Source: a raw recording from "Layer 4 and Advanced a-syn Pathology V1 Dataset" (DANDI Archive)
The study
Alpha-synuclein preformed fibrils, which seed Lewy-like aggregates, were injected into mouse primary visual cortex (V1), and neuronal calcium was imaged there in vivo months later.

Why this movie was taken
It is one of many recordings collected to follow V1 activity after injection, and was not chosen for what it shows; it may be uneventful. It is a spontaneous activity run in live Scnn1a-Cre:GCaMP8s mouse 1780, 5 months after injection; whether this mouse got fibrils or was a control is not stated. GCaMP8s, targeted mainly to layer 4 excitatory neurons, brightens when they fire; it does not label aggregates. Two-photon imaging, one plane, 10 Hz. Left: fluorescence, fixed contrast. Right: same field, rise above each pixel's 30th percentile in this clip (dF/F), black 0% to white +75%, extra smoothing, dim pixels damped; fine speckle is noise, embossed edges are tissue motion. The 150 frames, each averaging 4 raw frames (0.4 s), span 0 to 59.6 s of clip time, from raw frames 2210-2809 of 3000. Frames were rigidly aligned (largest shift 2 px); bleaching was not corrected. Averaging blurs fast events. Scale not recorded; picture may be rotated or mirrored.

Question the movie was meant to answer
Which cells, if any, change in calcium signal during a spontaneous run, when, where in the field, and do they change together or separately?

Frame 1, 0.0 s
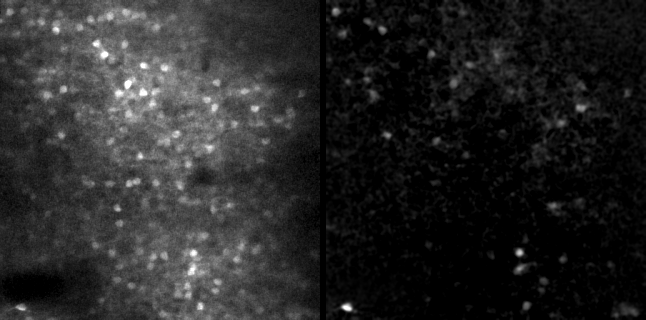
These are neurons of primary visual cortex in a living mouse, mostly layer 4 excitatory cells, which normally receive thalamic visual input and pass it to the upper layers through local recurrent circuits. When such a neuron spikes, calcium enters through voltage-gated channels and binds GCaMP8s, which brightens within tens of milliseconds and fades over a few hundred milliseconds or more as calcium is cleared, so each 0.4 s frame pools several spikes. Small round somata sit in a haze of labelled dendrites and axons, and the dark gaps, including a large one at the field's edge, are probably blood vessels or their shadows. No stimulus drives this run, so it asks how the circuit fires on its own, in tissue that may or may not carry seeded alpha-synuclein; GCaMP cannot show aggregates.

At this moment activity is sparse. Most visible cells sit near their own baseline, while a bright soma and its elongated neighbour in the lower cluster, a cell beside the large dark gap, and a scattering of weaker cells elsewhere are elevated. The neuropil is only faintly raised, in the upper part of the field, arguing against a population-wide burst. One frame cannot tell whether these cells are starting to fire or still clearing calcium from earlier spikes.

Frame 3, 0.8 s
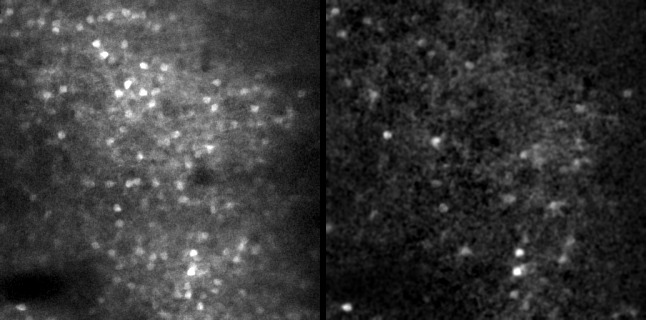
The circuit is handing activity from one set of cells to another while its background of axons and dendrites becomes more active. The neuropil rises slightly by 0.4 s and more broadly by 0.8 s, probably because many local and incoming fibres are firing weakly together. A small brain movement or shift in focus could add to such a diffuse rise, but would not readily explain cells changing in opposite directions.

In the lower cluster, the bright soma stays elevated, which suggests continued spiking, while a compact soma just beside it jumps between 0.4 and 0.8 s. The "elongated neighbour" noted earlier is probably this cell overlapping another cell or process. Two cells in the mid-left field also brighten by 0.8 s, as do weaker ones near the cluster. Meanwhile the cell beside the large dark gap and several upper-field cells dim, as expected when spiking slows and calcium is cleared. Recruitment is therefore still selective, not a population burst.

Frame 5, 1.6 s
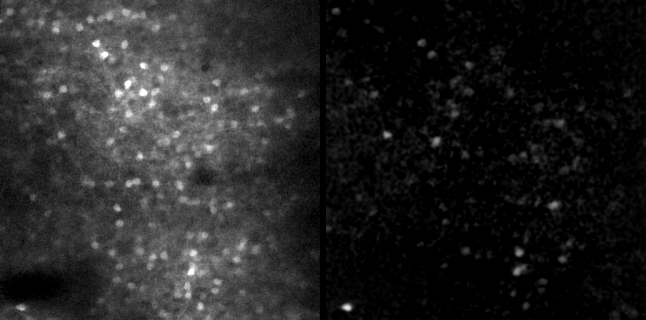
The shared background activity is subsiding, leaving a sparse set of individually active neurons. The neuropil falls through 1.2 s and is close to baseline by 1.6 s, probably because many fibres reduced their firing together and cleared calcium; a small focus shift could contribute. This was a brief, weak swell that did not grow into a population burst.

The two bright somata in the lower cluster step down over both intervals but remain elevated, consistent with slowing spiking plus calcium clearance. Part of their drop may be lost out-of-focus neuropil light. The mid-left pair also weakens but persists. Against this decline, a cell above and beside the lower cluster brightens by 1.2 s and then partly fades, while two neighbouring upper-field cells become modestly active and stay so. The cell beside the large dark gap dips and recovers, suggesting renewed spiking, though movement at the field edge could mimic this. Somatic firing is therefore only loosely tied to the shared background.

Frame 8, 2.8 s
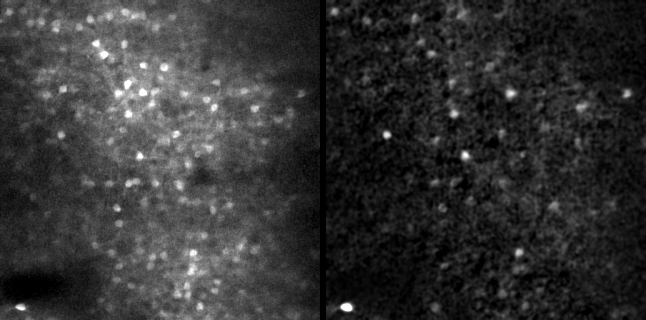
A new set of neurons is recruited out of a quiet background, and the neuropil rises only afterwards. At 2.0 s the neuropil is at its lowest, yet several central and upper-field somata are already brightening. By 2.4 s three of them rise sharply, together with a cell at the far edge and the cell beside the large dark gap, which suggests short bouts of spiking from shared input or local recurrent excitation. The cells do not stay in step: by 2.8 s some hold, others fade, and another soma near the edge brightens.

The broad neuropil rise at 2.8 s probably reflects many weakly active fibres, though slight dark edges beside some cells suggest movement or refocusing contributes. Its lag behind these somata strengthens the loose coupling noted earlier, without showing that they caused it. The mid-left pair now diverges, one cell rising and the other fading, while in the lower cluster one soma persists and its neighbour nears baseline.

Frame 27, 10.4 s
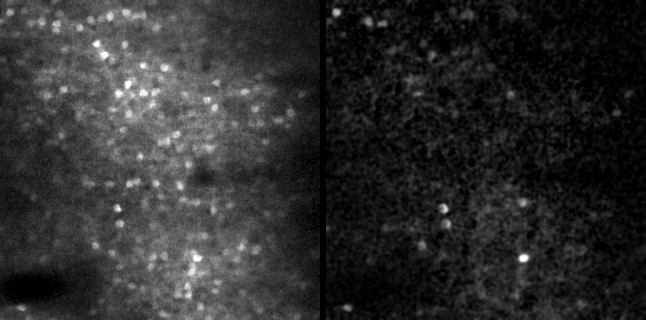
The circuit keeps replacing its active cells every second or two, and no burst recruits the whole population: even around 7.2 s, a busy moment, the active somata are a small minority. The cell at the far edge and one central soma peak at about 3.6 s, then fade. The cell beside the large dark gap dims to about half by 5.6 s, brightens again to a second peak at 7.2 s and then declines through 10.4 s, which suggests two bouts of spiking. One upper-central neuron bright at 2.8 s is near baseline from 4.0 s, fires strongly again at 9.2 s and is weak by 10.4 s, so it too produces separate bouts.

Two neighbouring cells left of centre are partly linked: one flares at 7.2 s, its partner joins by 9.2 s, and both are raised at 10.4 s, perhaps through shared input. By then a compact soma in the lower cluster, which jumped up at 9.6–10.0 s, is the brightest cell.

The neuropil swells at about 3.2, 6.0 and 9.2 s. At 8.4–8.8 s it is raised around and beyond the lower cluster while the upper left stays near baseline, which points to local rather than uniform input. Tissue jitter at 7.2–9.2 s makes weak cells doubtful.

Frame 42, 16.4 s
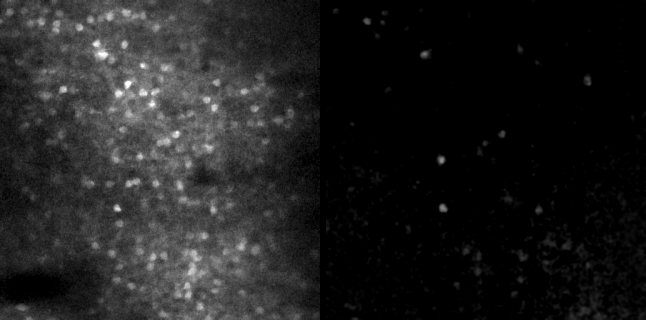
Activity becomes local, then broad, then nearly silent. At 11.2 s neuropil rises mainly around the lower cluster, where the bright compact soma gains active neighbours. By 12.4 s several somata there are raised together while most of the field is quiet, probably through shared local input or recurrent excitation. The group then changes members: the compact soma and one neighbour fade, while another cell in the cluster strengthens at 13.2–14.0 s.

At 14.0–14.4 s neuropil swells across most of the field, yet few somata stand out: one beside the small central dark gap and two in the lower cluster. By 15.2 s the swell persists mainly in the upper field, and by 16.4 s it is gone. The sampling is too coarse to call this a travelling wave. Cell bodies stay in register and equally sharp throughout, so a change of focus is an unlikely cause.

The linked pair left of centre separates: one cell peaks at 11.2–12.4 s while its partner fades. The first declines to 14.8 s, rises again at 15.6 s and is still raised at 16.4 s, so it fired more than once. A cell above it flares separately, brightening from 14.8 s to a peak at 15.6 s.

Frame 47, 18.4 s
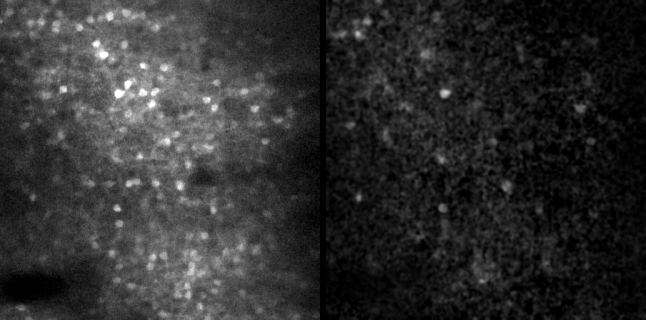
One upper-central neuron fires in two bouts while the background around it rises and falls twice. Its soma is quiet at 16.8 s, brightens at 17.2 s and peaks near 65% above baseline at 17.6 s. It loses more than half of that by 18.0 s and climbs back above 50% at 18.4 s. The neuropil changes by only a few per cent over the same steps, so the soma's swings are mostly its own spiking, clearing and renewed spiking.

Neuropil rises at 17.2 s, including a local patch around central cells that fades soon after, nearly vanishes at 18.0 s and returns more broadly at 18.4 s. Fibres pausing and refiring together would explain this, and the cell bodies show no loss of sharpness when the haze drops. The cell beside the small central dark gap partly follows these swings, so shared input and neuropil contamination are hard to separate there.

The long-active cell left of centre finally declines, and the one above it weakens too. Meanwhile a cell near the left edge peaks separately at 18.0 s, and a small upper-corner group is raised from 17.6 s. Recruitment remains selective.

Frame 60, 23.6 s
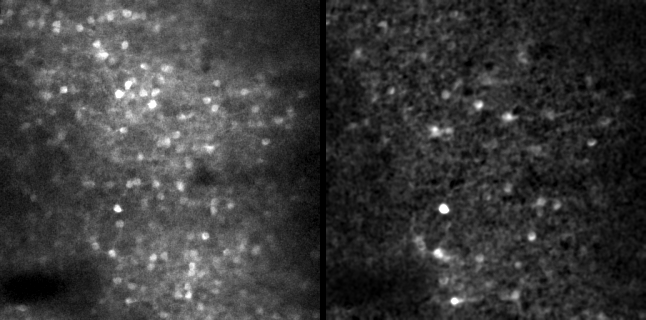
The network drops into a near-silent moment, then recruits cells one after another, and one neuron fires hard throughout the recovery. At 20.0 s the neuropil is close to baseline, yet the cell beside the small central dark gap is at its peak (19.6–20.0 s). This shows that its spiking can separate from the background it partly followed before. It fades by 22.0 s.

The long-active cell left of centre brightens at 19.2 s, nearly drops out at 20.0 s and returns weakly at 20.8 s. It is then intensely bright from 21.2 to 23.6 s, which suggests sustained or repeated bursts, since a compact soma this bright is hard to explain by neuropil or motion.

Neuropil returns first in the lower field at 20.8 s, then more widely. A cell well above the long-active one flares at 22.4–22.8 s and dims by 23.6 s as its immediate neighbour rises. That neighbour and two central somata climb together, all three above 60% by 23.2–23.6 s, so they may share an input. Somata next to the large dark gap join as well, one from 21.2 s and another abruptly at 23.6 s. Motion makes the fainter streaks near the gap uncertain.

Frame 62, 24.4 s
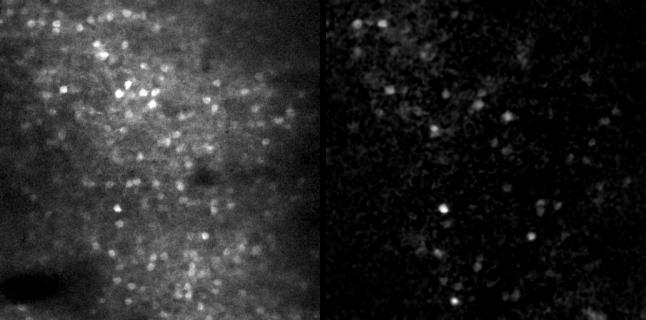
The shared background switches off while a few neurons keep firing, so the recruitment that followed the quiet moment at 20.0 s ends unevenly. Neuropil eases at 24.0 s and is close to baseline across the lower and right field by 24.4 s. That is fast but possible for GCaMP8s if many fibres stop together: in mouse V1 its signal halves about 0.2 s after a visual stimulus ends (PMC10060165). The cell bodies keep their sharpness through the drop.

The long-active cell left of centre dims only slightly and stays very bright, so its bout has now outlasted the swell. A compact soma above the lower cluster, rising since 23.6 s, peaks at 24.0 s and stays raised, and one at the lower edge persists. The soma next to the large dark gap fades stepwise, as expected from calcium clearance, while two cells below it are raised mainly at 24.0 s.

In the upper corner, a soma already active beforehand is joined by its neighbour, and by 24.4 s both stand out within the only patch of neuropil still raised. This suggests shared local input, although some of that haze may contaminate their signal.

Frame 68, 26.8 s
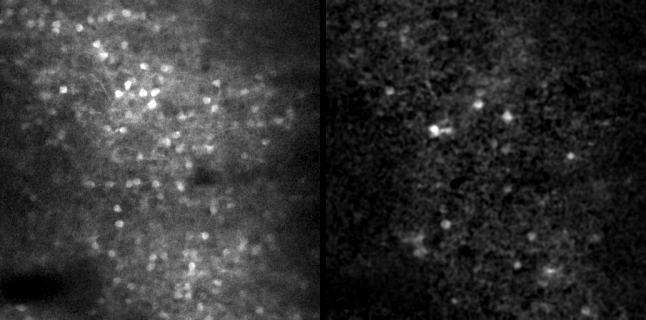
The long-active cell left of centre ends its bout as the shared background collapses and then swells again. That cell fades stepwise from 24.4 s to near baseline by 26.8 s, slower than a simple stop in firing would predict, so its spiking probably tapered off. Its neighbour below brightens only at 26.8 s, so the two can be active in turn as well as together.

At 25.2 s neuropil almost vanishes across the whole field for a single frame. Active somata look dimmer too, but most stand out from their surroundings nearly as much as before and stay sharp, so they mainly lost the overlying haze. Neuropil then climbs across the field through 26.8 s. A focus change is unlikely, because the cell bodies stay equally sharp. Many fibres becoming active together is the simpler reading, and a fine process lit in the upper left is probably one of them.

Clearer somatic events stand out: one mid-left cell strengthens from 26.0 s, and so does the signal beside it, which is the separate neighbour that flared alone at 22.8 s. A cell toward the right flares at 26.0–26.4 s, then weakens. The upper-corner pair has faded, so its joint activity was brief.

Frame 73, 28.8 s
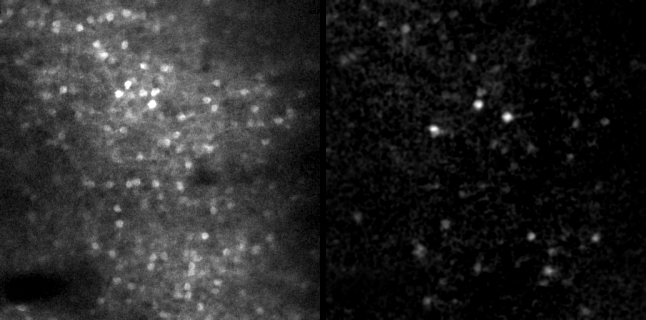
Three neurons in the upper-central field now fire together through a sustained bout that the shared background does not follow. The mid-left cell was already strong, and the two central somata climb sharply at 27.2 s, hold near the display ceiling through 28.0 s and dim only slightly by 28.8 s. Two seconds of brightness suggests continued or repeated spiking. The same three also brightened together at 23.2–23.6 s and dipped in between, so this is their second joint bout within about four seconds. Repetition makes shared thalamic or recurrent input more likely than a single overlap would, but does not show that they are connected. The neighbour beside the mid-left cell fades by 27.6 s while the soma persists.

A cell above the lower cluster joins the bout, strongest at 27.2–27.6 s and weaker by 28.8 s. One near the far edge rises only at 28.0–28.4 s, and the neighbour below the long-active cell fades within about 0.8 s, a short event.

Neuropil dips, partly recovers at 28.0 s and nearly vanishes by 28.8 s except in the upper left, while the trio stays bright. Their drive therefore does not depend on the summed activity of the fibres around them.

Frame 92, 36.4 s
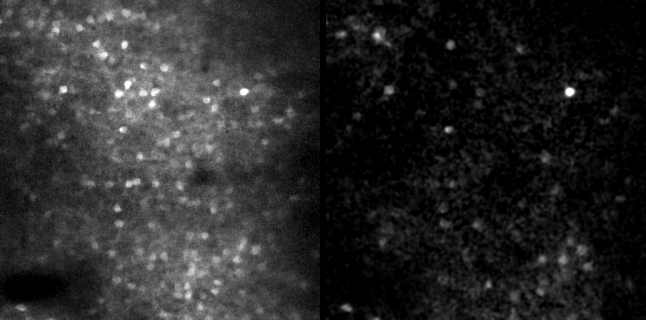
The trio ends its bout unevenly, and the circuit passes through a patchy background swell and near-silence before a new set of cells switches on abruptly. All three somata dim through 30.0 s, and the upper-central one stays raised longest, still visible at 31.2 s. Their shared drive probably ended then.

Neuropil rises at 31.2–31.6 s, falls at 32.0 s and rises again by 32.8 s, probably from weak firing in many fibres. Meanwhile the cell beside the small central dark gap is briefly active and one above the lower cluster stays active, peaking near 32.8 s. An upper-field soma brightens from 32.4 s, peaks at about 33.6 s and declines slowly, and a lower-field soma fires a burst at 34.4 s.

At 34.8–35.2 s almost everything is near baseline, with cell bodies as sharp as before, so this reads as a real lull. Within the next 0.4 s the neuropil returns across the field and several separate somata jump together at 35.6 s. One toward the right reaches the display ceiling and holds it through 36.4 s, indicating sustained strong firing. A soma beside the trio's now-quiet mid-left cell joins and persists, while the others fade. By 36.4 s several lower-cluster cells and an upper-corner pair are modestly raised.

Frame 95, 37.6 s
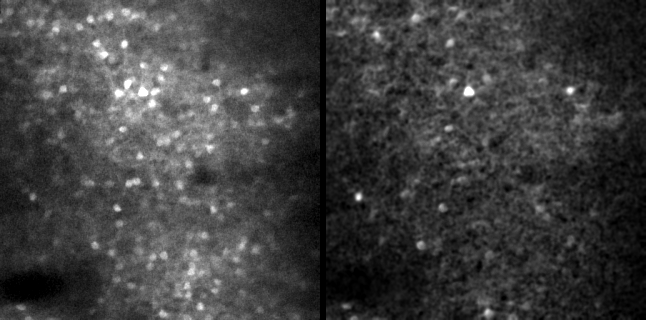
The circuit recruits another staggered set of cells, and the shared background swells only after several have started firing. A central soma that is barely raised at 37.2 s reaches the display ceiling by 37.6 s. So abrupt and compact a rise suggests a strong burst, and it far exceeds the surrounding neuropil. The soma toward the right holds through 36.8 s and then dims, as expected if its burst ended and calcium is clearing, perhaps with some continued spiking.

Elsewhere, a cell near the left edge brightens progressively from 36.8 s, and one left of centre joins at 36.8 s but is weaker by 37.6 s. A third, above the large dark gap, appears only at 37.2 s. The lower-cluster group has faded, so its joint activity was brief.

Neuropil rises slightly at 37.2 s and broadly at 37.6 s, most in the upper field. Many weakly active fibres probably contribute, but refocusing could add to so diffuse a rise.

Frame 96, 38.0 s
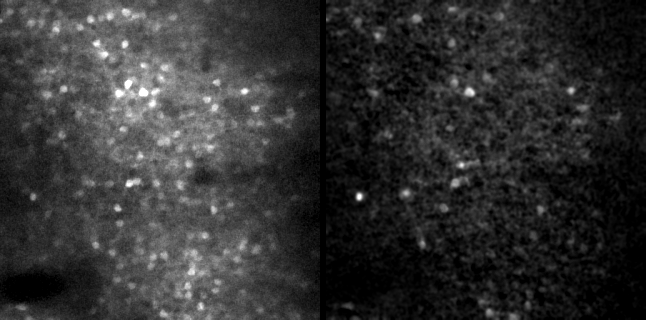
The shared background falls back within 0.4 s while several neurons keep firing or start to, so somatic activity again separates from the neuropil. The haze drops across most of the field, most clearly in the left and lower parts, and lingers faintly toward the centre and right. Cell bodies stay sharp and barely move, so many fibres quieting together is the better explanation.

The central soma dims only slightly from its abrupt peak, consistent with calcium clearance after a strong burst, perhaps with a few further spikes. The cell near the left edge brightens a little further as its surroundings darken, which points to continued spiking. The cell to its right brightens, and two compact somata close together nearer the centre rise almost from background. Their shared onset hints at common input, though faint extensions beside both could be processes, neighbouring cells or motion. Meanwhile the soma toward the right fades, while the one above the large dark gap holds steady.

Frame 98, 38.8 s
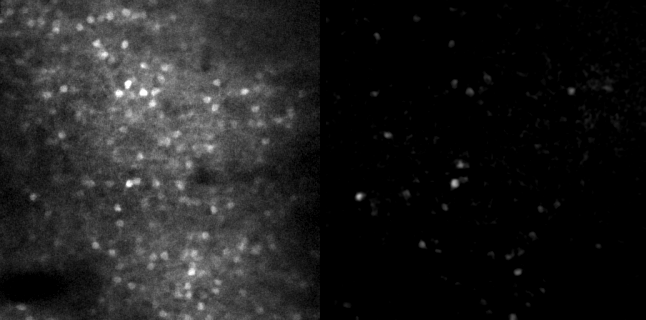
The shared background falls silent in two steps while a few neurons fire through the first, so this swell ends much as earlier ones did. Neuropil thins across the field at 38.4 s and is almost gone by 38.8 s. The cell bodies keep their sharpness and positions, so the drop fits many fibres stopping together better than a change of focus. Lost haze still exaggerates the simultaneous dimming of somata.

The two compact somata that rose together now diverge: the lower reaches the display ceiling at 38.4 s, against a darkening background, indicating a strong burst, while the upper dims. Their drive is therefore only partly shared. The extension beside the lower soma does not flare with it and matches a dimmer body in the fluorescence, so it is probably a neighbouring cell.

A lower-cluster cell also flares at 38.4 s and then fades, a brief event. The central soma keeps declining, as expected from calcium clearance, while the left-edge cell remains raised but weakens by 38.8 s.

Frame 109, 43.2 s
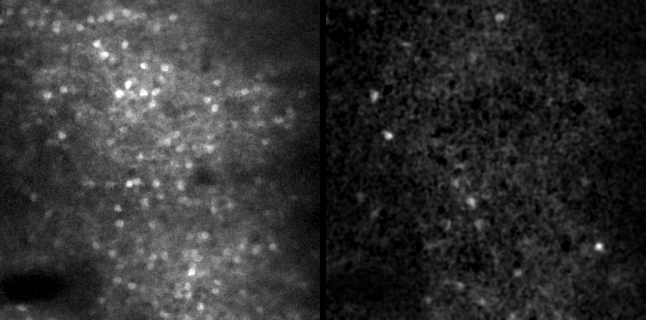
The circuit falls into the deepest lull of the clip so far, and then a few neurons fire strong bouts before the shared background returns. By 40.4 s almost every soma and the neuropil have dropped to baseline. The background is about a quarter below its usual level, nearly evenly across the field. Cell bodies stay sharp and in place, so this is not refocusing. Resting somata dim by about a tenth too, so a general dimming, from illumination or blood absorption, may add to a true pause in firing.

The lower of the two compact somata stays bright at 39.6 s, dims in the lull and is back near the display ceiling from 40.8 to 41.6 s while most of the field is quiet, so it probably fired a second burst. By 43.2 s it has faded, and a soma just below it, weak since 40.8 s, is brighter. A cell near the edge opposite the large dark gap flares by 41.2–41.6 s, dips and recovers, suggesting repeated spiking. A mid-left cell reappears at 41.6 s and stays strong, joined by one above it at 43.2 s.

Neuropil, patchy at 40.8–41.6 s, rises across the field only at 43.2 s, probably because many fibres fire weakly together. Many of the new dark spots are resting cell bodies that do not brighten with the haze, so those neurons stay quiet within the swell.

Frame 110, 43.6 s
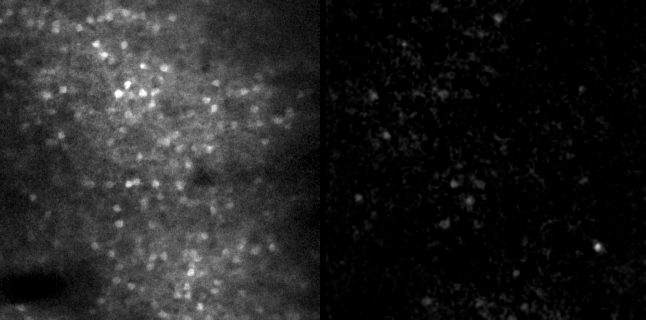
The shared background switches off within 0.4 s, leaving a few neurons above baseline. Neuropil falls to near zero across the centre, right and lower field, with only a faint patchy remainder in the upper left. Many fibres may have stopped firing together. The tissue shifts by less than a cell's width between these moments and cell bodies stay sharp, so movement does not explain so broad a loss. It can, however, change the outline of one central soma, a crescent at 43.2 s and rounder now.

The cell near the edge opposite the large dark gap dims but remains the brightest, which suggests continued spiking or slow clearance after a strong burst. The two mid-left cells drop sharply, so their joint activity was brief, although lost haze exaggerates the fall. A small central group stays weakly raised: its brightest member fades towards the level of the soma above it. A separate cell near the left edge becomes clearer as the surroundings darken, without a clear rise of its own.

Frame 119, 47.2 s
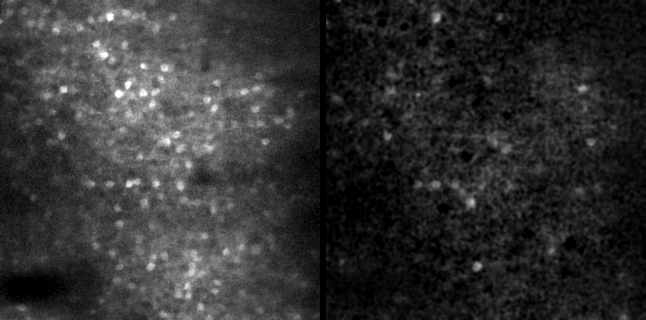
Activity becomes local, then broad. At 44.0 s the neuropil is nearly silent, yet the upper soma of the small central group flares and the one below it strengthens. This points to their own spiking rather than background haze. Both fade by 45.6 s, and the cell near the edge opposite the large dark gap drops by 44.8 s, as expected once bursts end and calcium is cleared.

Neuropil rises mainly in the upper left at 45.2 s, and at 46.0 s several upper-left and mid-left somata, with the neuropil around them, are raised while the rest of the field is almost silent. They persist at 46.4 s, so shared local input or recurrent excitation is likely.

By 47.2 s the neuropil swells across most of the field. Cell bodies stay sharp and in register, so many fibres firing weakly is more likely than refocusing, and several of the new dark spots are resting cell bodies that do not join the swell. Compact somata still stand out: one at the top, one in the lower cluster, and the lower central soma, which had begun recovering at 46.4 s and has probably fired again. The upper-left group no longer dominates.

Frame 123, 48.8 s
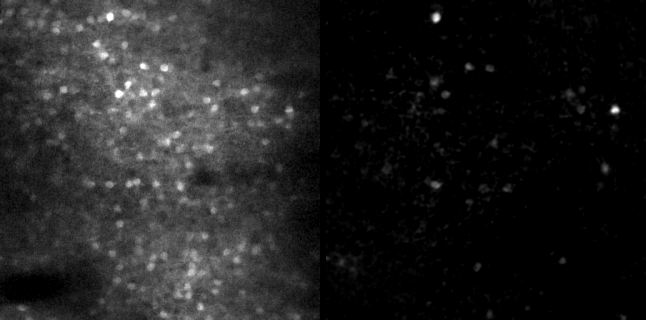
Two widely separated neurons fire strong, overlapping bouts that outlast the shared background. The soma at the top, already raised at 47.2 s, is at the display ceiling by 47.6–48.0 s and dims only slightly by 48.8 s. An upper-field soma near the edge opposite the large dark gap, a different cell from the one that fired along that edge at 41.6–44.0 s, rises from background at 47.6 s, is at the ceiling by 48.0 s and stays near it. Their brightness as the haze disappears points to their own spiking, probably repeated, but the offset onsets are weak evidence for common input.

Other cells fire more briefly. An upper-central soma flares at 48.4 s and fades by 48.8 s, while the lower-cluster and lower central somata decline early, as expected from calcium clearance.

Neuropil persists unevenly through 48.0 s, thins first in the lower field at 48.4 s and nearly vanishes by 48.8 s. The staged loss suggests that fibres quieted regionally before the rest. Cell bodies stay equally sharp through the last drop, so it needs no change of focus.

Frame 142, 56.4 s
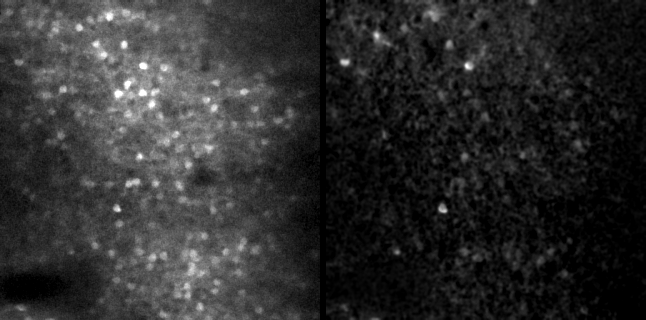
Activity moves between local groups and then spreads as a background swell. The two strong bouts of 48.8 s fade by 50.0–51.2 s, as expected when spiking stops and calcium is cleared, though the edge cell rekindles weakly at 51.6 s. Neuropil is raised mainly in the upper left at 50.0 s and slightly more in the lower field by 51.2 s, so fibre activity may be regional. Several somata beside the small central dark gap rise together: at 50.4 s one reaches the display ceiling with neighbours at about half that strength or more, and they fade by 51.6 s. This compact group probably shares local input.

From 52.4 s a central soma and one in the lower cluster fire strong bursts. The central cell declines gradually through 55.2 s, slowly enough to suggest tapering spikes, while a neighbour above it flares twice, at 52.4 and 54.0 s. An upper-field soma stays raised from 52.4 s, even when the neuropil is low at 55.2 s. Movement blurs the image around 52.8 s, so weaker events there are uncertain.

At 56.4 s neuropil returns, mostly in the upper field, and three widely separated somata flare: one near the left edge, one upper-central, and the long-active cell left of centre, which fires again.

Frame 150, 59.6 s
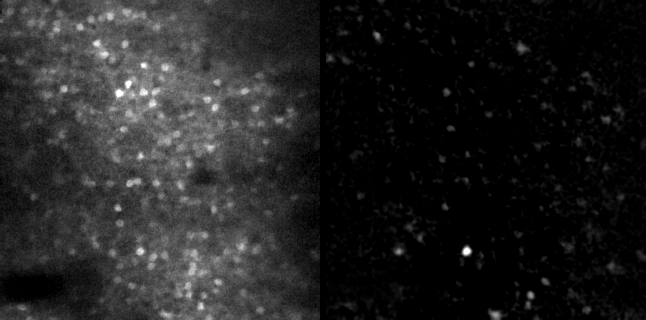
Two neurons in the lower field start firing within the same 0.4 s beside one that is already active, and one then keeps firing after the shared background falls silent. By 58.0 s a soma near the lower cluster jumps from near background to the display ceiling and stays there through 59.6 s, which suggests sustained or repeated spiking. A cell near the lower edge jumps with it and fades from 58.8 s. A third, toward the large dark gap, was never silent: it is still raised at 56.8–57.6 s, peaks at 58.0 s and declines slowly. The paired onset hints at shared input, but the cells do not stay in step.

The three cells from 56.4 s decline at different rates, and the left-of-centre one rises again briefly at 58.8 s. Neuropil persists through 58.8 s and is nearly gone by 59.2 s, with cell bodies as sharp as before, while an upper-field soma remains raised until it weakens at 59.6 s. The clip thus ends as it ran: selective somatic bouts, loosely tied to the background, with no population-wide burst.

